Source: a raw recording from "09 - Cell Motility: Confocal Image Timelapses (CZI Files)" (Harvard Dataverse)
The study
Live cells with a constitutive red reporter were imaged hourly in hydrogels (3D culture inferred) to track motility. Species, cell type and gel composition are not stated. Conditions are Control, Stiff and CondMed (inferred: untreated, gel stiffening, conditioned medium), each with three gels and three fields per gel, in four sessions.

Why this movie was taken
It is one routine recording from that set, not chosen for what it shows: Stiff, gel 2, field 3, first session. Both panels show one 639 µm field (10x/0.30, 1.07 µm/pixel before shrinking from 1024 to 598 px). Left, grey: red reporter, maximum projection of 27 planes (nominal step 5.67 µm), so depth is lost. Right: the same signal in red over brightfield, middle plane only, used to track gel drift. There are 11 frames, 1 h apart, labelled hours 2-12; what hour 0 marks and the treatment timing are unknown. Contrast is fixed within the movie; the brightest parts saturate. Drift in xy and focus is uncorrected: whole-field motion is gel or stage drift, and cells may brighten or fade by changing depth. Brightfield also shows objects outside the imaged depth; large round outlines are unidentified.

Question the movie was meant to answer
Do individual cells in this gel change position or shape over 10 h, beyond any motion shared by the whole field?

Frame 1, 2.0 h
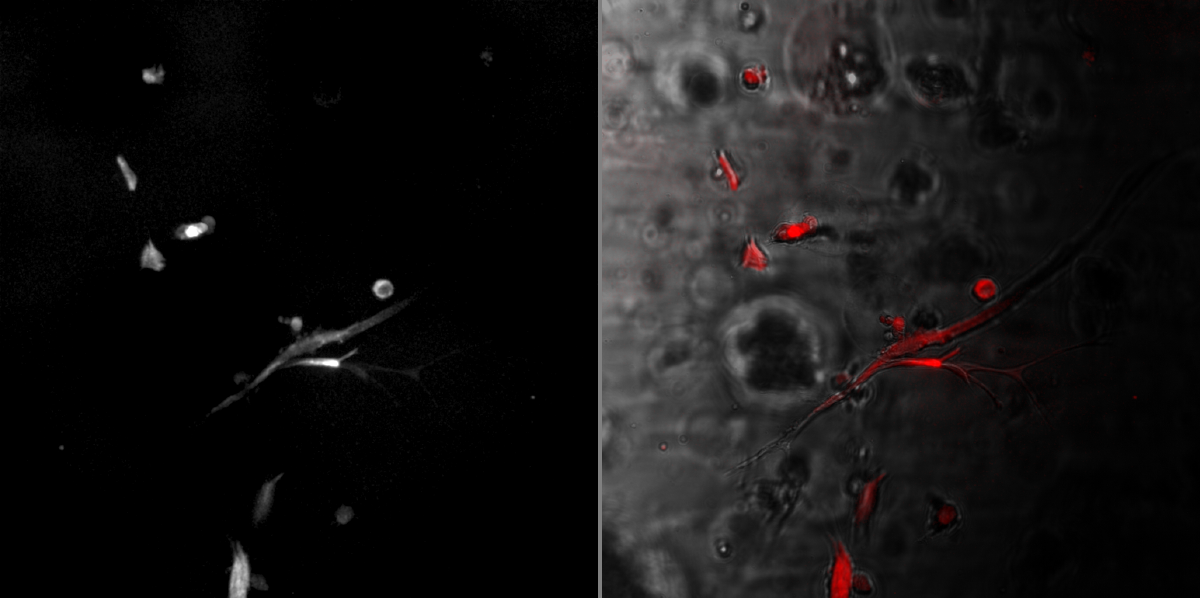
These are reporter-expressing cells embedded in a hydrogel, where movement probably depends on the same machinery as in other 3D matrices. Actin-driven protrusions probe the gel, adhesions grip it where binding sites exist, and actomyosin pulls the body forward, while the mesh must yield, be degraded or already offer a path. A stiffer network can give firmer traction but also confine the cell, so the recording asks whether individual cells move or reshape beyond shared gel drift. The reporter shows cell bodies, not adhesions or force.

At 2 h the population is sparse and mixed in shape. Several cells are compact and round, about 20 µm across, as expected of cells that are confined, poorly attached or unhealthy. Others are short spindles or wedges, some with pointed or frayed ends, so they have already polarised or spread. Near the centre, a thick elongated cell runs at least 200 µm alongside a brighter one whose process splits into fine branches, showing that long extensions can exist in this gel. Brightfield follows the thick strand well beyond its reporter signal, perhaps as an unlabelled or out-of-depth extension, or a channel in the gel. Small round bodies beside the pair could be blebs, debris or separate cells. One frame cannot show who is migrating.

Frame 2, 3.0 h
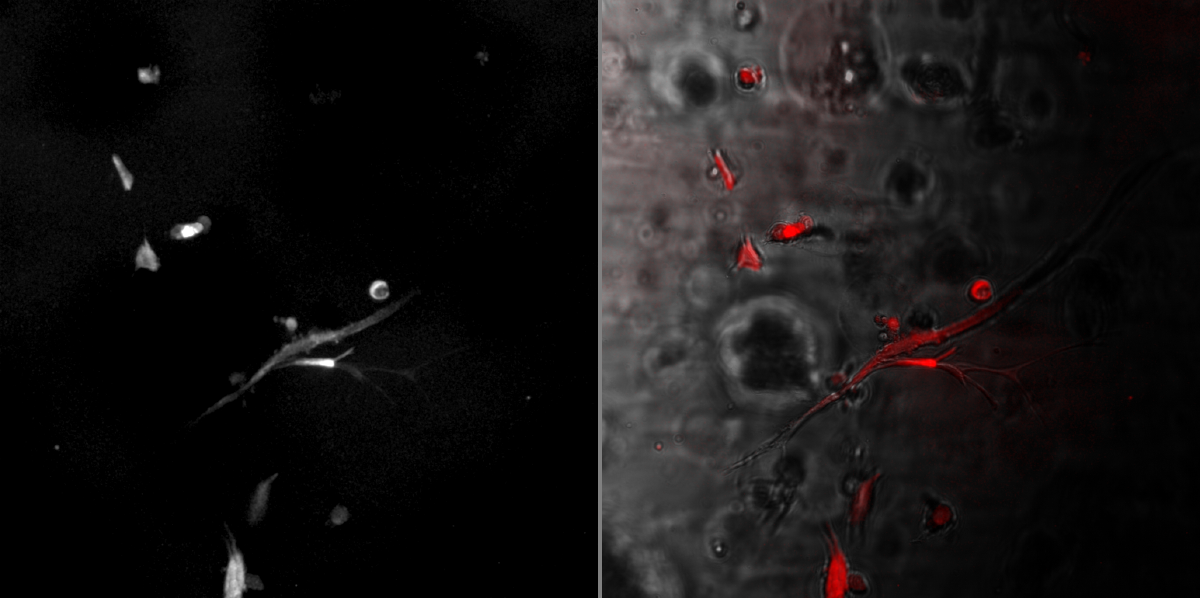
Most cells stay put in the gel over this hour, and the changes I can see are at their edges rather than in body position. Cells, small debris and unlabelled brightfield outlines all shift together by roughly 5 µm, so this is gel or stage drift, not migration.

Beyond that drift, the wedge-shaped cell shows a sharper, longer spike at its lower corner, in brightfield as well as in reporter, while its base holds position. Its upper point gains only 1-2 µm, too little to call growth in one hour. Actin-driven probing without net traction would produce the spike, although a depth change could mimic it. The large cell at the bottom edge shows faint reporter farther along its upper prong, but brightfield already traced that prong at 2 h, so it need not be advancing.

The elongated pair holds its course. Its fine branches keep their brightness while the opposite tail becomes visible further out, through either depth or cytoplasm entering the strand. The small bodies beside it keep their arrangement. Blebs usually retract within minutes in other cells (PMC4632591), so debris or separate cells now seem likelier.

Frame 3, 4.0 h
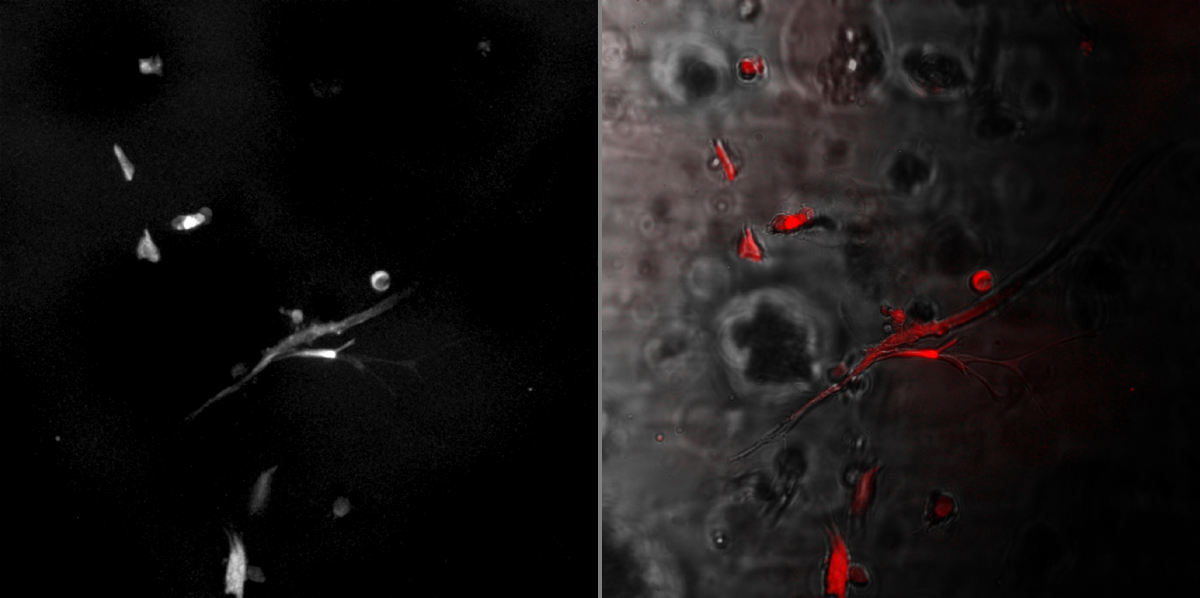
Most cells are still anchored where they were, and whatever activity they have is at the margins. Cells, debris and unlabelled outlines share a shift of about 10 µm, so the gel or stage drifted roughly twice as far as in the previous hour. After allowing for that, the spindle, the bright clustered cell and the round cells stay within a few micrometres of their places.

The wedge-shaped cell keeps its upper point, but the spike at its lower corner is gone from brightfield as well as from reporter, and its frayed side edge is smoother. A protrusion that failed to hold and was withdrawn without pulling the body along would look like this, although slight depth drift could hide so thin a tip. The large cell at the bottom edge shows less reporter in its upper prong, yet brightfield still traces that prong, so I would not call it retraction.

The small bodies beside the elongated pair slip together by perhaps 3-5 µm relative to it, suggesting loose attachment. Reporter reaches slightly further along the pair's tail, but brightfield already showed that strand, so this need not be growth.

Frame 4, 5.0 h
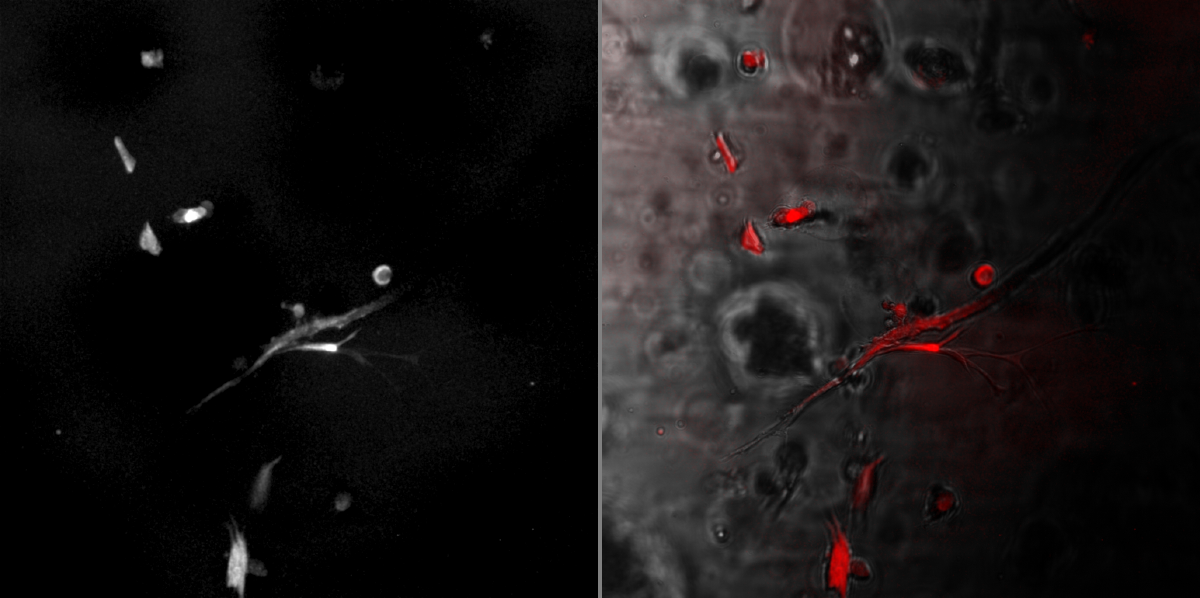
Most cells remain held in place in the gel for another hour, and what changes is at most the outline of single cells. Cells, debris and unlabelled outlines shift together by about 7 µm, and the round cell, spindle, clustered cell and elongated pair keep their spacing to within a few micrometres of that drift.

The wedge-shaped cell changes its base: it looks less broad and more slanted, one corner drawn in by perhaps 3-4 µm while its upper point holds. Actomyosin pulling in one weakly held edge could do this without moving the body, but a slight tilt or depth change would look similar.

In the elongated pair, the bright cell's short upper branch tapers to a thin tip 3-5 µm farther out, as actin-driven probing would produce. The thick cell's reporter ends about 10 µm sooner at its far end, along a strand still continuous in brightfield, so cytoplasm may be leaving that stretch or the stretch may be leaving the imaged depth. The small bodies now move with the pair, so the slip at 4 h may have been uneven drift rather than evidence of loose attachment.

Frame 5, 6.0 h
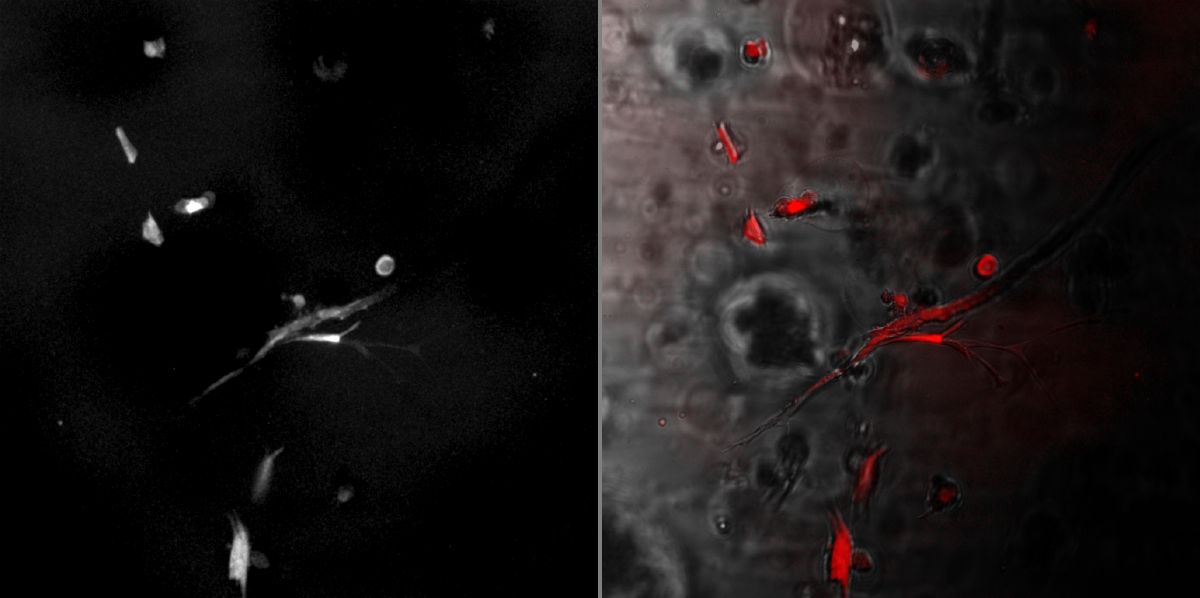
Cell bodies are still not migrating measurably. Cells, debris and unlabelled outlines all move the same way by about 10 µm, and the spindle, clustered cell, round cell and elongated pair keep their spacing to within a few micrometres. That continues the earlier drift, so it reflects gel or stage motion.

The wedge-shaped cell keeps its slanted base and upper point. A persistent outline suggests the change at 5 h was more than a passing flicker, but any further reshaping is only 2-3 µm, too small to call active retraction. The large cell at the bottom edge keeps its upper prongs, with no clear advance.

The spindle below the pair brightens while a smaller round cell beyond it shows a shrinking patch of reporter. Opposite changes in cells that do not move suggest that one is entering the imaged depth and the other leaving it. The round cell beside the pair looks more evenly filled, perhaps from slight rotation or rearranged contents. These cells may be held by the surrounding mesh or simply be inactive; shape alone cannot separate confinement from poor health.

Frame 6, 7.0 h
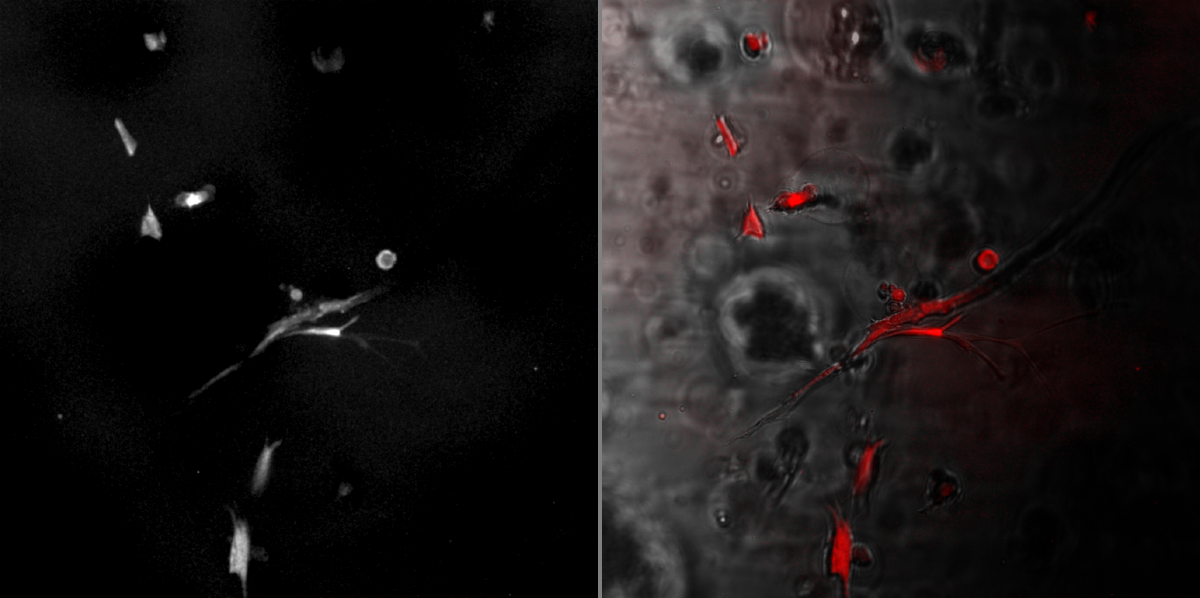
The wedge-shaped cell again becomes the clearest case of a cell reworking its edge without travelling. Cells and unlabelled outlines share a drift of about 6-7 µm. Against that drift, the wedge's apex and one lower corner hold position, while the corner drawn in at 5 h pushes back out by roughly 7 µm. A thin brightfield process now runs beyond it, and the base curves inward between the two corners.

An arched edge between pointed corners is typical of adherent cells whose contractile cortex is pulled taut between anchors, so this cell is probably gripping at its tips. Rotation or a depth change could also contribute. The slanted base I called persistent at 6 h was therefore reversible.

Elsewhere the spindle, round cell and elongated pair keep their spacing. The small bodies beside the pair rearrange by perhaps 5 µm, which suits loosely held debris or small cells. Some cells look clearer while others dim, probably from focus drift.

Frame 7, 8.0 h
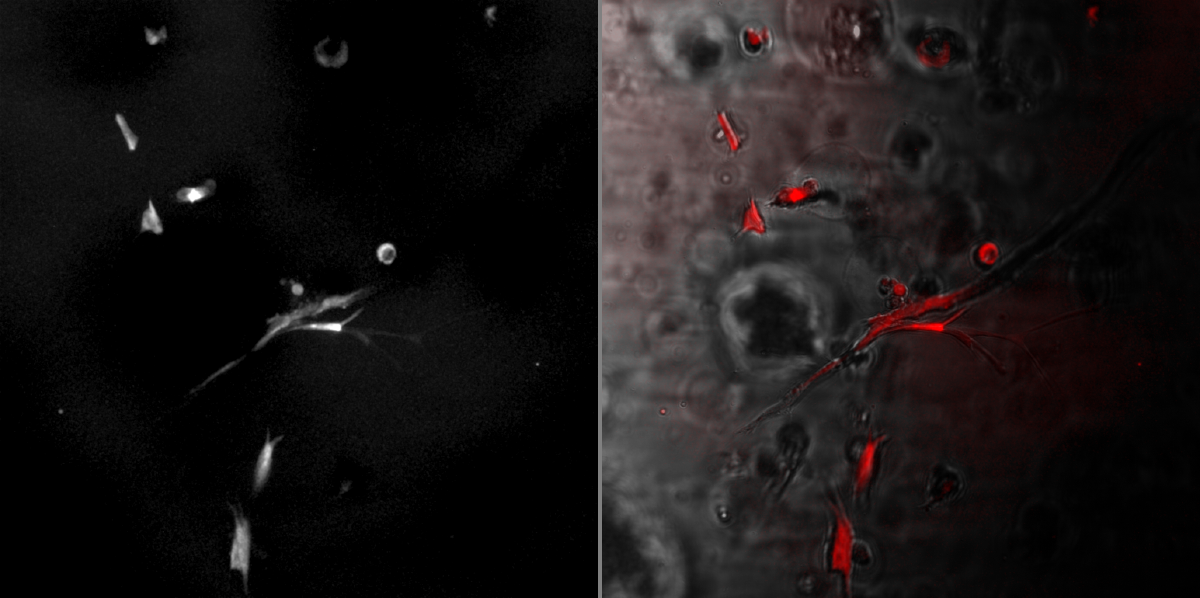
Cell bodies stay anchored while fine processes at their edges change. Cells, small bodies and unlabelled outlines share about 5 µm of drift, and the round cell, clustered cell, wedge and elongated pair keep their spacing beyond it.

The wedge keeps its apex and arched base, while reporter now shows in a thin spike about 8-10 µm long at the corner that pushed back out at 7 h. Brightfield already hinted at this process, so cytoplasm filling it or a better depth could explain the signal. A rear retraction fibre is less likely, because the body has not moved away from it.

The brighter cell of the pair extends its short upper branch by roughly 4 µm. That restores about the reach it had at 5 h, which it had lost by 7 h, so the branch seems to probe out and back rather than grow steadily. The spindle below brightens by about 40% and reporter strengthens in a second prong that brightfield traced from the start, so it is probably entering the imaged depth rather than lengthening. The thick neighbour's reporter ends another 7 µm sooner along a strand still continuous in brightfield, continuing a trend that began at 5 h.

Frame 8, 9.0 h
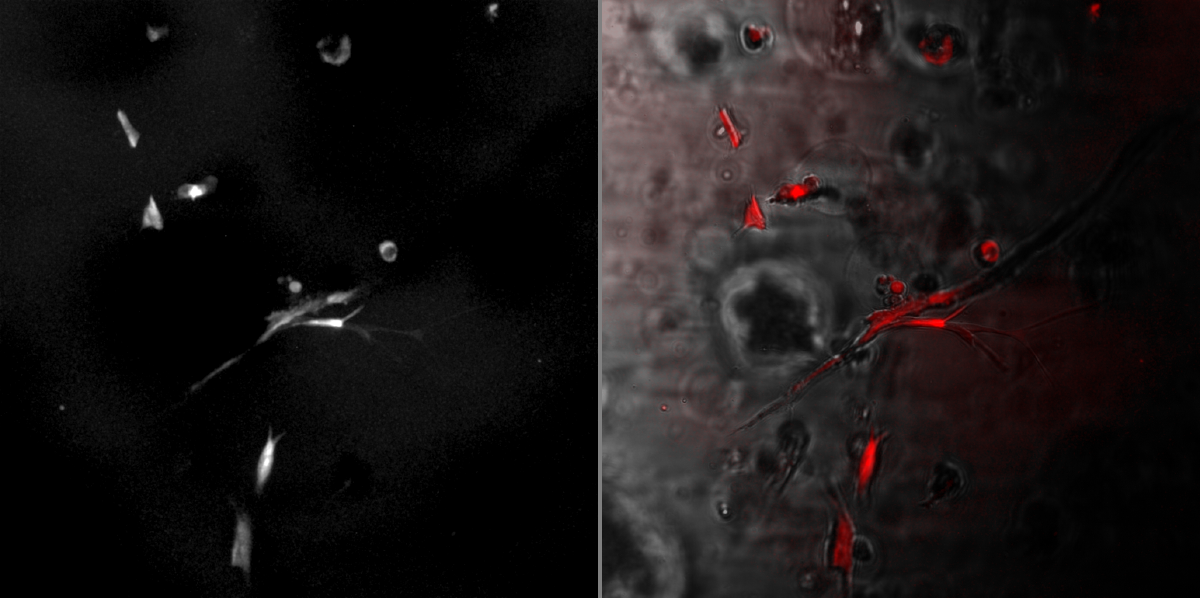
The long cell stays in place while its reporter grows more uneven, which could mean cytoplasm shifting along it or parts of it leaving the imaged depth. The shared drift is only about 4 µm this hour, and beyond it the spindle, wedge and round cell keep their places. A bright stretch toward the thick cell's far end, already present in earlier hours, now stands out because the region before it dims by more than a third. The reporter's far end comes in by about another 6 µm, and the narrow stretch joining the tail to the body is nearly dark. Contractile cortex squeezing cytoplasm along a thin process could do this, but a tilted or wavy cell changing depth would look the same.

The tail's frayed tip now tapers to one point about 10 µm farther out in brightfield than at 8 h. That only regains the position it showed in the first hours, so sharper focus explains it better than probing. The bright neighbour's short branch neither advances nor retracts clearly, so its gain at 8 h has held.

The large cell at the bottom edge dims by about a third while a round cell near the top and the spindle below the pair brighten, which suggests depth drift rather than a shared loss of reporter.

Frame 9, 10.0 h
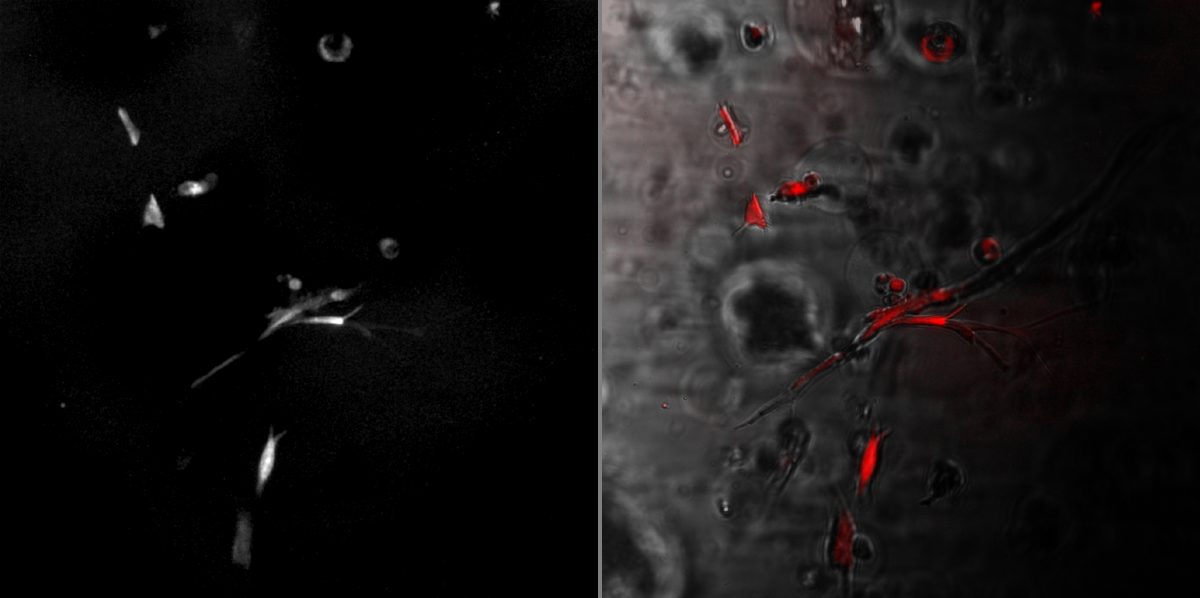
The cells are still anchored, and this hour argues against much cytoplasm flowing along the long cell. Shared drift is only about 3 µm, and the spindle, wedge and elongated pair keep their spacing beyond it. The bright stretch near the far end of the thick cell narrows to a compact spot roughly 15-20 µm across without travelling. The spot itself is dimmer than at 9 h, and reporter beyond it ends about 11 µm sooner. The spot therefore looks like what remains visible as the strand around it fades, not a pool filling with cytoplasm from elsewhere. A local bulge, perhaps around a nucleus, is another possibility.

The wedge keeps its apex, two corners and arched base, which fits contractile cortex held taut between anchors. Its thin corner process loses reporter but remains in brightfield, so it has not retracted. Even steady cells such as the wedge are about a tenth dimmer in this frame, so faint processes would drop out first.

The round cell beside the pair loses about half its signal and the clustered cell about a fifth, more than that general dimming, and the bottom cell keeps fading. The round cell near the top meanwhile shows a clearer reporter crescent around a dark interior, perhaps cytoplasm around a vacuole or large nucleus. Loss in some cells and gain in another keeps depth drift likely.

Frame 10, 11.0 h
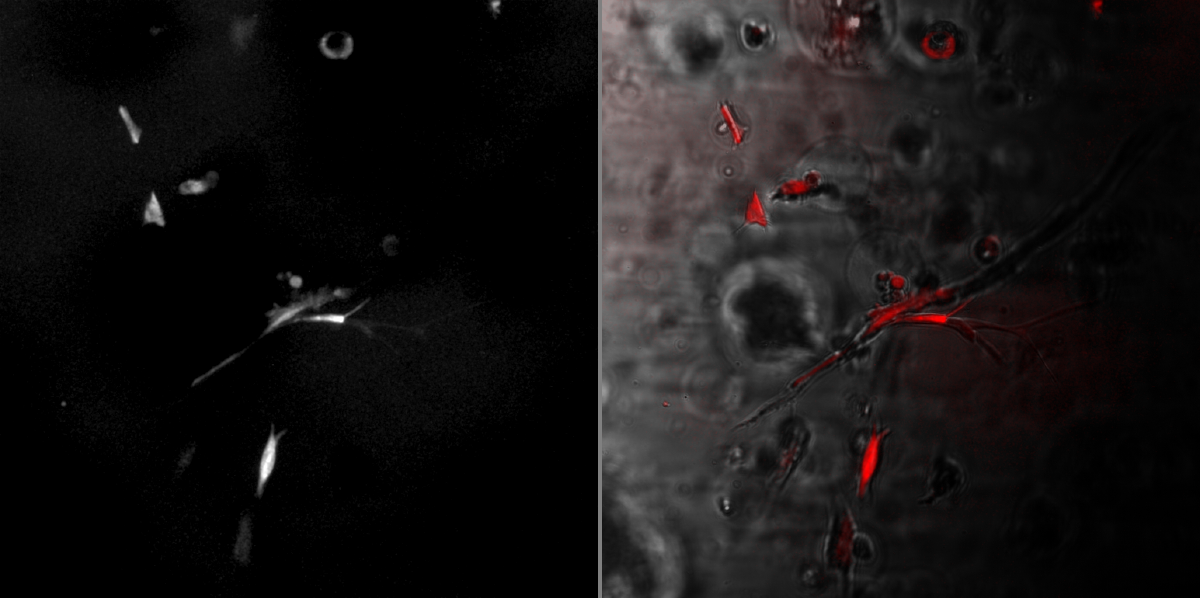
The bright neighbour in the elongated pair is probably probing the gel with one process while its body stays anchored. Shared drift is only about 2-3 µm, and beyond it the cell's short upper branch reaches roughly 7-8 µm farther along the same line, looking thinner and straighter. This is its longest reach so far. The projection would include the branch at any depth within the stack, so refocusing inside it cannot explain the gain, although a tip entering the imaged depth still could. With the gain at 5 h that was lost by 7 h and the regained reach at 8 h, this suits actin-driven probing that comes and goes. The body does not follow, so there is no sign of net traction.

The thick cell's compact spot loses about a third of its signal and blends into the strand, so I would not treat it as a stable bulge; a depth change suits it better. The wedge keeps its apex, arched base and corner process.

The round cell beside the pair falls to less than half its signal, and the bottom and clustered cells keep dimming, while faint cells elsewhere brighten, again pointing to depth drift.

